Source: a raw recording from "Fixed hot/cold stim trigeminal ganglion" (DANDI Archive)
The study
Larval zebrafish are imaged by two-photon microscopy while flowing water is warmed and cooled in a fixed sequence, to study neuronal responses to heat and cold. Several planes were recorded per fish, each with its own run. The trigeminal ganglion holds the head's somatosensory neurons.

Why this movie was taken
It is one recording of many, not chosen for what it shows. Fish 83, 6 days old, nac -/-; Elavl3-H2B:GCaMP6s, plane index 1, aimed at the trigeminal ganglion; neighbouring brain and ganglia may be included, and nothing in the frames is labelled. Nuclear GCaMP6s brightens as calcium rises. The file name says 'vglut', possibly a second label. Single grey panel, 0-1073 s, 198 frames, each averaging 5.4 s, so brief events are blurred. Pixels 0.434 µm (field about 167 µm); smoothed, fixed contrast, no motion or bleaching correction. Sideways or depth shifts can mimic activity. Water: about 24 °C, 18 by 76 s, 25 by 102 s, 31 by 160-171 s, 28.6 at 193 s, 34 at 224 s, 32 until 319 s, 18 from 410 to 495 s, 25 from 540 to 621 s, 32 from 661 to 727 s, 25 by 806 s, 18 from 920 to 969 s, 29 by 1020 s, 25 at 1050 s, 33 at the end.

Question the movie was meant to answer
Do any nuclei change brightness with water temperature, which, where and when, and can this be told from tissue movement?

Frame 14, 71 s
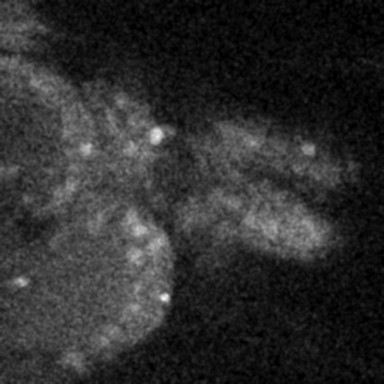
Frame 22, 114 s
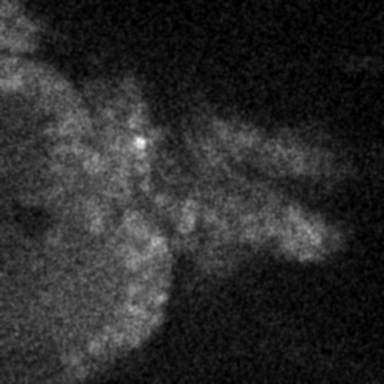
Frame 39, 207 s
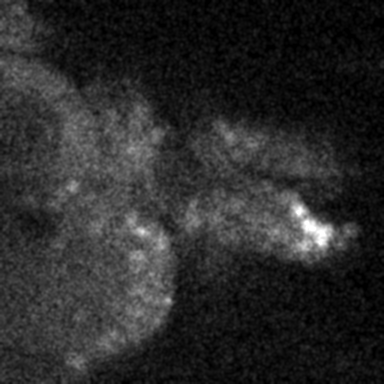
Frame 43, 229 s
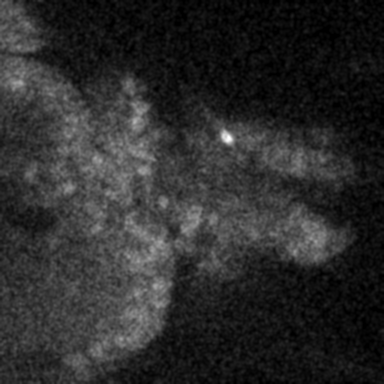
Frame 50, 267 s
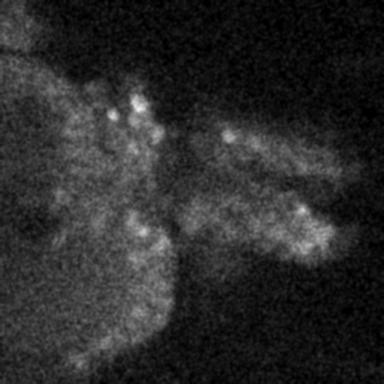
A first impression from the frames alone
One brain nucleus is active near both thermal extremes and joins the heat bursts of the peripheral tip. Seen: a nucleus in practically the same place is bright at 60 s and visible at 398 and 458 s in cold, and brightens with the tip at 212, 272, 654 and 714 s in warmth (also 288, 730 and 746 s in the notes), while it is weak between. In cold it lights without the tip, so it is not simply a follower of those ganglion cells. Inference: it may report a state common to both extremes, such as arousal, aversion or a swim attempt, instead of hot or cold.

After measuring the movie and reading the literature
One brain cell fires in heat and cold
In one larval zebrafish, a single brain cell lit up in brief episodes during all three cold spells and the two long hot spells but almost never in between, and when hot it tended, loosely, to light with a cluster of heat-responding sensory cells outside the brain.

What cannot be tested comes first: there is no tail or nerve record, no neighbouring plane and no repeat of this cell. The claim is one nucleus in one fish, chosen from 79 detected spots by its appearance.

The nucleus, about 5 µm wide beside the brain's notch, is plain in raw hot and cold frames and dark between. After registration it is on in 24 of 50 frames below 21.5 °C, 25 of 59 at or above 29 °C, and 2 of 89 between. By visit, it fires in 3 of 3 cold spells and both long hot plateaux, but does not pass threshold in two brief hot visits, one largely out of focus and one cut off by the end of the recording.

Depth is the main hazard, because each warming shifts the imaged plane. In focused frames the pattern holds: 24/50, 2/61, 18/35. Intermediate frames whose local tissue matches event frames are on in only 1 of 15, or 1 of 36 with a looser match. A constantly bright nucleus drifting in and out is therefore unlikely. Two cells stacked in depth are harder to dismiss: hot and cold events share a centroid to 0.3 µm, yet local tissue in hot and cold event frames matches only moderately (median 0.58).

Coincidence with the peripheral tip is real but loose. Across the hot plateaux, correlation is 0.52 (shuffle p=0.005). The second plateau carries it (0 of 18 shifts as high); the first alone does not reach significance (0.35; 2 of 21). The nucleus misses tip bursts at 310 and 708 s and fires without them at 223, 321 and 763 s. The tip is raised in only 1 of 25 cold on-frames. At 5.4 s a frame, order is unknown.

The meaning is untested. Activity that comes and goes at nearly constant 32 °C argues against a plain thermometer (inference). The cell could receive heat and cold pathways together, as 17 of 30 rat wide-dynamic-range neurons did, or report a state such as arousal or a swim attempt. Cold co-activity with other brain spots and a slight motion rise at cold events (p=0.018) lean to state; hot events (p=0.09), and tip bursts that ignore motion, do not. Zebrafish raphe heat responses occur without movement.

No clear copy appeared in five other fish at unmatched planes; fish 81 has one weak candidate, on in 15/49 cold, 2/80 intermediate and 6/54 hot frames. No source paper was found. Two-ended thermal neurons are known in mammals; this zebrafish case was not found in print. Adjacent planes, faster frames and tail recording would decide.

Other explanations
1. Two cells stacked in depth, one hot and one cold: about 15-20%. For: drifting plane, cold-hot local match only 0.58 median. Against: same centroid and width, good match for frames 12/40 (0.86). Not excludable in one plane.
2. Focus drift revealing a constantly bright nucleus: about 3%. Against: focus-matched intermediate frames 1/15 and 1/36 on, single-frame reversals in unchanged tissue.
3. Chance after selection from 79 spots: about 5%. Three spots had p<0.01 against 0.8 expected. Only 5 active visits, so the effective sample is small.
4. Tip coincidence merely because both are active in heat: about 10% for that part. Against: plateau-only shuffle p=0.005; for: first plateau alone not significant.
5. Shared external fluctuation in flow or temperature during heat: not excluded; the supplied temperature points are coarse. Compatible with (a).
6. Mechanical movement brightening both: about 3%; motion index barely changes.

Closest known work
NEAREST, opened at matching passages: PMC8687733, rat spinal wide-dynamic-range neurons; 17 of 30 respond to both noxious heat and cold (means 43 and 20 °C). Same: one central neuron, both extremes. Differs: rat spinal cord, anaesthesia, brief contact stimuli, no simultaneous ganglion imaging reported in the passages read. Left as new: a zebrafish brain instance in flowing water, with loose coincidence with ganglion bursts, n=1.
PMC5282529 (opened at matching passages): larval zebrafish raphe excited and NPVF cells suppressed by laser heat, also without tail movement. Same: central heat responses in zebrafish. Differs: no cold arm in the passages read.
PMC9095721 (opened at matching passages): oxytocin neurons activated by TRPA1 stimulation and linked to defensive movement. Differs: no hot/cold comparison in the passages read.
PMC4508848 (abstract only): chemical stimuli of opposite hedonic value; not temperature.

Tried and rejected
First window was too low and missed the nucleus; corrected in a check. Unregistered maximum search picked up a second nucleus at (83,174) near 1020 s; excluded by a fixed registered ROI. Focus PCA, whole-image and local structure matching: drift is real but does not explain the pattern. Motion index: weak, non-specific. Automatic screen also flagged (162,285) here: slow, at the brain margin. Most candidates in other movies rejected on crops and traces. other3 registration had outliers to -58 px. A check failed; a check gave no output and was rerun.
PROCESSING: 13-frame (5.4 s) averaging blurs timing, so 'coincident' means within about 5 s and order is unknown; it could merge separate events into one frame but could not create a bright nucleus only at the extremes. Fixed contrast is per movie and cannot vary with temperature; single-plane imaging could merge two stacked cells. The whole recording is used, so excerpting is not an issue.

